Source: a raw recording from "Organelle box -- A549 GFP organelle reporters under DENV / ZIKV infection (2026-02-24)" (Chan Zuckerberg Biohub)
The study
Live A549 human lung adenocarcinoma cells, each well carrying one GFP-tagged organelle marker (MAP4, TOMM70, VPS35, ATG101, RAB11A or PEX3), were imaged in 3D every 6 h on a spinning-disk confocal. There were two uninfected replicate wells, one dengue-infected and one Zika-infected.

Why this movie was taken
It is one field of uninfected control well A5, part of a collection made so that organelles can be compared with and without infection; it was not chosen for any event. Left: GFP-tagged RAB11A, a marker for recycling endosomes, as a maximum projection that may not span the cells' whole depth, reduced in size and shown at gamma 0.7 with fixed contrast; the brightest parts can saturate. Right: label-free phase, one plane, reconstructed from brightfield. Virtual-stain channels are not shown. Scale 0.352 µm per pixel. Only 4 frames, at 0, 6, 12 and 18 h after the first; filming began a few hours after virus was added to the infected wells. Cells can move, divide or detach unseen between frames. Bleaching, drift and focus are uncorrected. Fields of one well may overlap and are not independent replicates.

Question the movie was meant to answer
In uninfected cells, how do the RAB11A signal, its distribution, and the cells' number and shape compare across 18 h?

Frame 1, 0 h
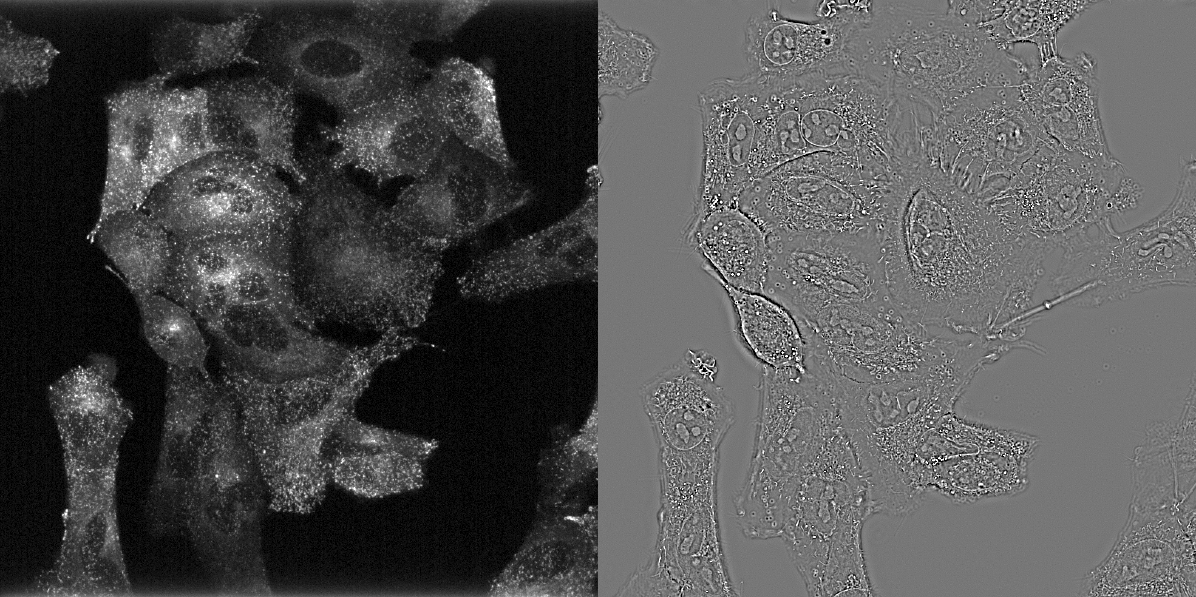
These A549 lung carcinoma cells are sorting membrane through their recycling system, which RAB11A organises. In its GTP-bound form, RAB11A sits on recycling endosomes and recruits effectors that couple them to microtubule and actin motors, returning receptors and adhesion proteins to the surface. GDP-bound RAB11A can be extracted into the cytosol, so the GFP tag reports both vesicles and a soluble pool. This uninfected well sets the baseline for judging whether dengue or Zika rearranges the compartment; frames 6 h apart can compare its layout but cannot follow individual vesicles.

At the start, the cells form a loose, spread island with bare substrate around it. Most carry scattered RAB11A puncta over a diffuse haze, with nuclei excluded. Several also gather signal into a bright patch beside the nucleus, probably the pericentrosomal recycling compartment, although no centrosome marker confirms this. Puncta also collect at some free edges and tips, consistent with carriers near sites of membrane delivery. Neighbours differ severalfold in brightness, probably through unequal expression, though cell thickness contributes to a projection. Most cells are flat with prominent nucleoli, but two at the island's margin are compact and strongly refractile; they could be poorly spread, nearing division or recently divided, and one frame cannot decide.

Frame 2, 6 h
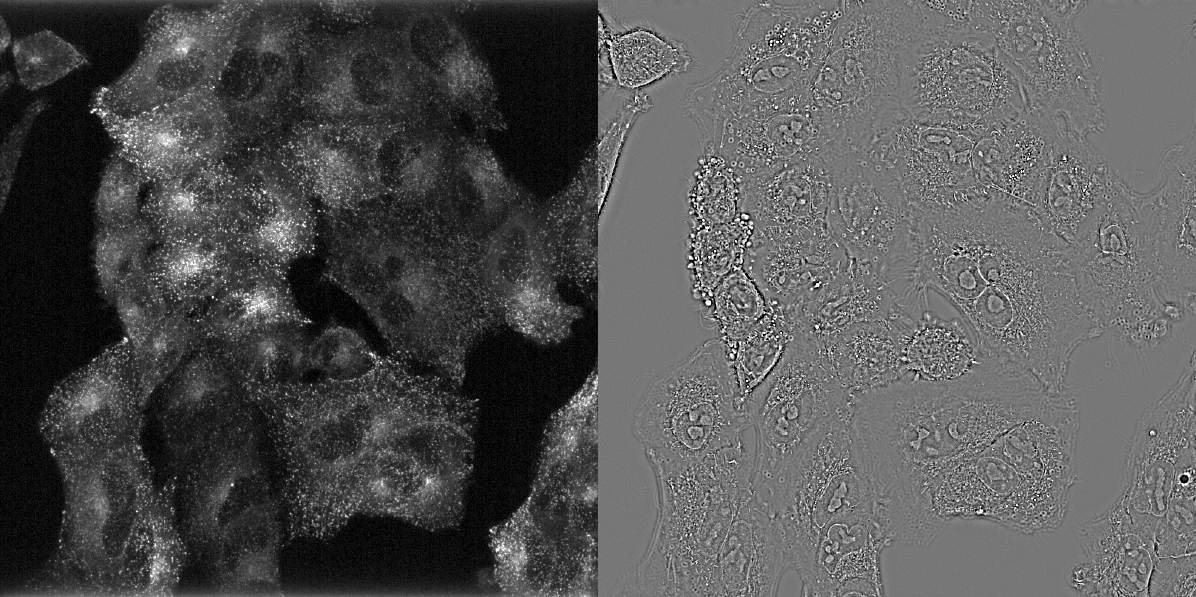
The cells have spread and filled in, covering about 74% of the field against 59% at 0 h, while their recycling compartments keep the same layout. A column of cells along the island's left side has bright juxtanuclear RAB11A patches, but cells there already held such patches at 0 h, about as bright. Peripheral puncta persist too, and mean RAB11A signal over the covered area is unchanged. Spreading and crowding have therefore not visibly pulled the compartment inward.

The island is also rearranging internally. A large, dim cell with three clustered nuclei has shifted them nearly 30 µm, assuming it is the cell whose clustered nuclei sat beside a refractile edge at 0 h, and a bare gap has opened on the side it left.

Where two compact cells sat at the left margin, a chain of four now lies, the upper two covered in bleb-like surface bumps. Two divisions would fit, making the "nearing division" reading more likely, but no mitosis was caught and migration could also supply cells. Another compact, blebbed cell borders the gap; respreading after mitosis or early stress are both possible.

Below it, the cells occupy far more substrate. Two RAB11A foci about 17 µm apart flank an interphase nucleus there, with a second nucleus lying against it. They could be separated centrosomes of one cell, or belong to two close neighbours or a binucleate cell.

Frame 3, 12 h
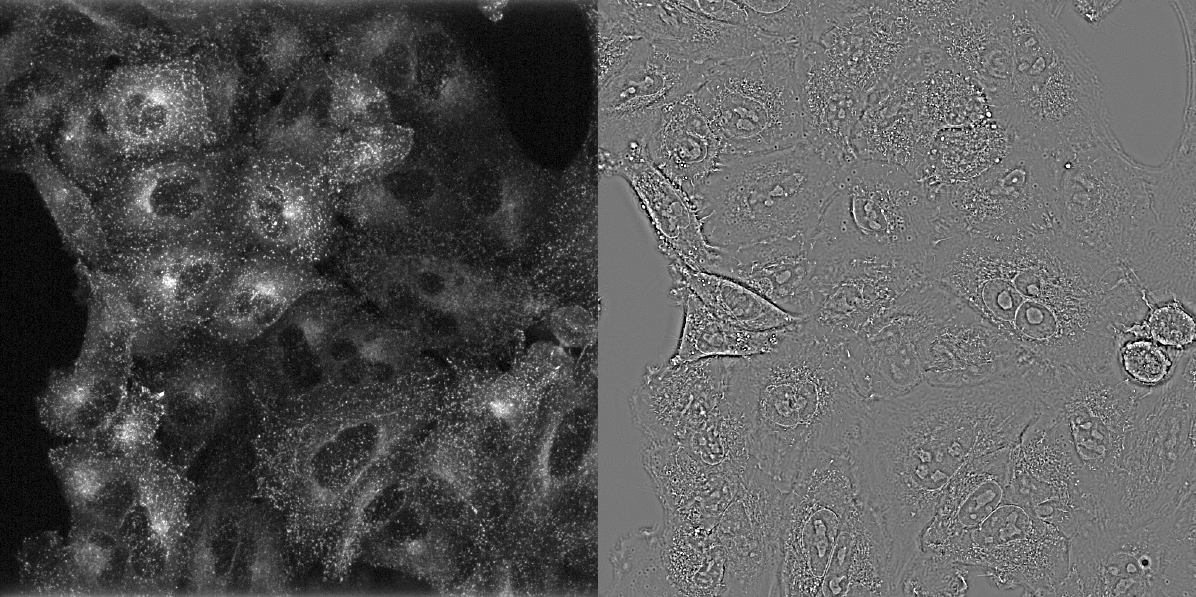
The cells are closing into a nearly continuous sheet that covers about 90% of the field. The central gap and most of the cleft on the right have been covered, probably by both spreading and proliferation. Mean RAB11A signal over the covered area is unchanged, so the added signal comes from added cell area rather than brighter cells. The left-margin cells have largely lost their blebs and now lie stretched along the edge, and flat cells occupy the place of the blebbed cell at the gap. That favours recovery, perhaps respreading after division, over death, although identities across 6 h are inferred.

The clearest candidate for a division is a pair of equally bright, compact cells in the upper middle of the sheet, pressed together along a blebbed border. In another uninfected well, a rounded, fibre-tethered cell was followed 6 h later by a similar bright, blebbed pair. Two rounded cells touching at the right could also be new daughters. The two close nuclei below the former gap are not evidence of one, because both were already side by side at 6 h; one modest RAB11A focus remains beside them. The large cell with three clustered nuclei persists, probably after an earlier failed cytokinesis.

RAB11A still gathers beside nuclei in many left-hand cells, one ringing its nucleus, while broad, flat neighbours keep dispersed puncta. Recycling layout thus differs more between cells than over this interval, a spread any infection effect must exceed.

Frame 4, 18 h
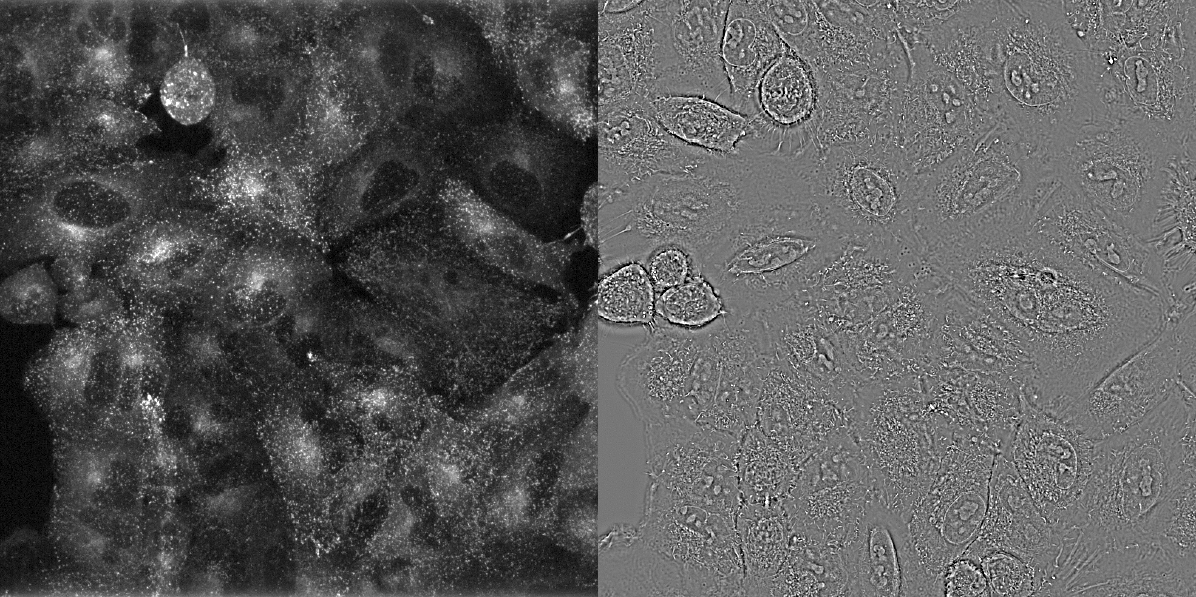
The sheet is still growing, now over about 97% of the field, as individual cells round up within it. In the upper left, a cell has pulled into a near-sphere about 20 µm across, leaving bare substrate and fine attachments like retraction fibres, which suggests mitotic rounding. It is probably the bright cell whose RAB11A ringed its nucleus at 12 h. RAB11A vesicles now fill it, several of them large, with no dominant patch, so the recycling compartment may have dispersed; RAB11 endosomes are described as spread through the cytoplasm in metaphase and anaphase (PMC12395799). A rounded, fibre-tethered cell in another uninfected well looked alike and gave way to two bright cells, which strengthens the mitotic reading. No chromosomes or spindle can be identified, and early detachment remains possible; rounding also brightens a projection.

Three compact cells now sit at the left margin, and a touching pair has appeared at the bottom, perhaps recent daughters. The right-hand rounded pair is gone from its place, by respreading or departure. Farther up that edge, a partly visible cell is drawn in and fringed with fibres; it may be another cell rounding or one of the pair. Cells have covered the upper-right clearing. Several left-centre cells keep juxtanuclear RAB11A.

Across 18 h, this control thus combines crowding and reversible shape changes with persistently mixed RAB11A layouts, without a uniform shift.

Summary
A549 cells return internalised receptors and adhesion proteins to their surface through recycling endosomes. RAB11A organises this traffic by recruiting motor-linked effectors. At 0 h, a loose island of cells carried scattered RAB11A puncta over a diffuse pool, with juxtanuclear clusters in some cells. By 6 h, the cells had spread and packed together; left-hand cells held prominent clusters beside their nuclei, as cells there had at 0 h, and kept peripheral puncta. Compact, blebbed cells bordered the island and a gap that opened beside a multinucleate cell. By 12 h, the sheet had nearly closed and the left-margin cells were stretched and largely free of blebs. A bright pair joined along a blebbed border suggests a division between frames, as does a touching rounded pair. At 18 h, the sheet covered nearly all the field, while one cell had rounded up, full of RAB11A vesicles and tethered by fine fibres. Spreading, migration and probably proliferation together built the sheet, while individual cells kept different recycling layouts.

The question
The movie answers this partly. Cells in view clearly increase, from roughly 25–30 nuclei at 0 h to about 45–50 at 18 h counted by eye, but migration and field edges prevent a growth rate. Cells change from an island with free edges (59% of the field at 0 h, 74% at 6 h) to a crowded sheet (90% at 12 h, 97% at 18 h), with rounding or blebbing in a few at a time. RAB11A persists as puncta plus juxtanuclear clusters throughout, with no uniform shift; left-hand clusters are about as bright at 0 h as later. Total signal rises because cells cover more area: mean signal over covered substrate stays within about 3%, and puncta per area within about 5%. A constant average could still hide opposing effects of expression, thickness, bleaching and focus, and per-cell levels need segmentation. One field cannot represent the well, although one other field of this well and one of the second control well also filled in without a rise in mean signal.

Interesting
1. The rounded cell at 18 h holds many RAB11A vesicles, some large, without one dominant cluster. Its recycling compartment may have dispersed at mitotic entry. Rounding is certain; mitosis is only probable, though a similar cell in the other control well was followed by two bright, blebbed cells. A DNA dye, a tubulin marker and imaging every few minutes would test it.

2. A broad cell has three clustered nuclei at 6 and 12 h and weak, dispersed RAB11A. Clustered nuclei are already visible in a dim cell there at 0 h, and two large nuclei beside a small round body at 18 h, so it probably persists without dividing. Failed cytokinesis is plausible, and depleting RAB11 disrupts abscission in HeLa cells (PMC12395799), but low reporter expression could be coincidental. Lineage tracking and comparing RAB11A between mononucleate and multinucleate cells would help.

3. Juxtanuclear RAB11A was present in left-hand cells before the sheet closed and differs among crowded neighbours later. Crowding therefore does not visibly drive clustering here; differences between cells, such as cell-cycle stage or expression, may matter more. Confidence is low because thickness also brightens projections. Patterned cell densities, 3D measurements, a centrosome marker and a cell-cycle reporter could separate these explanations.

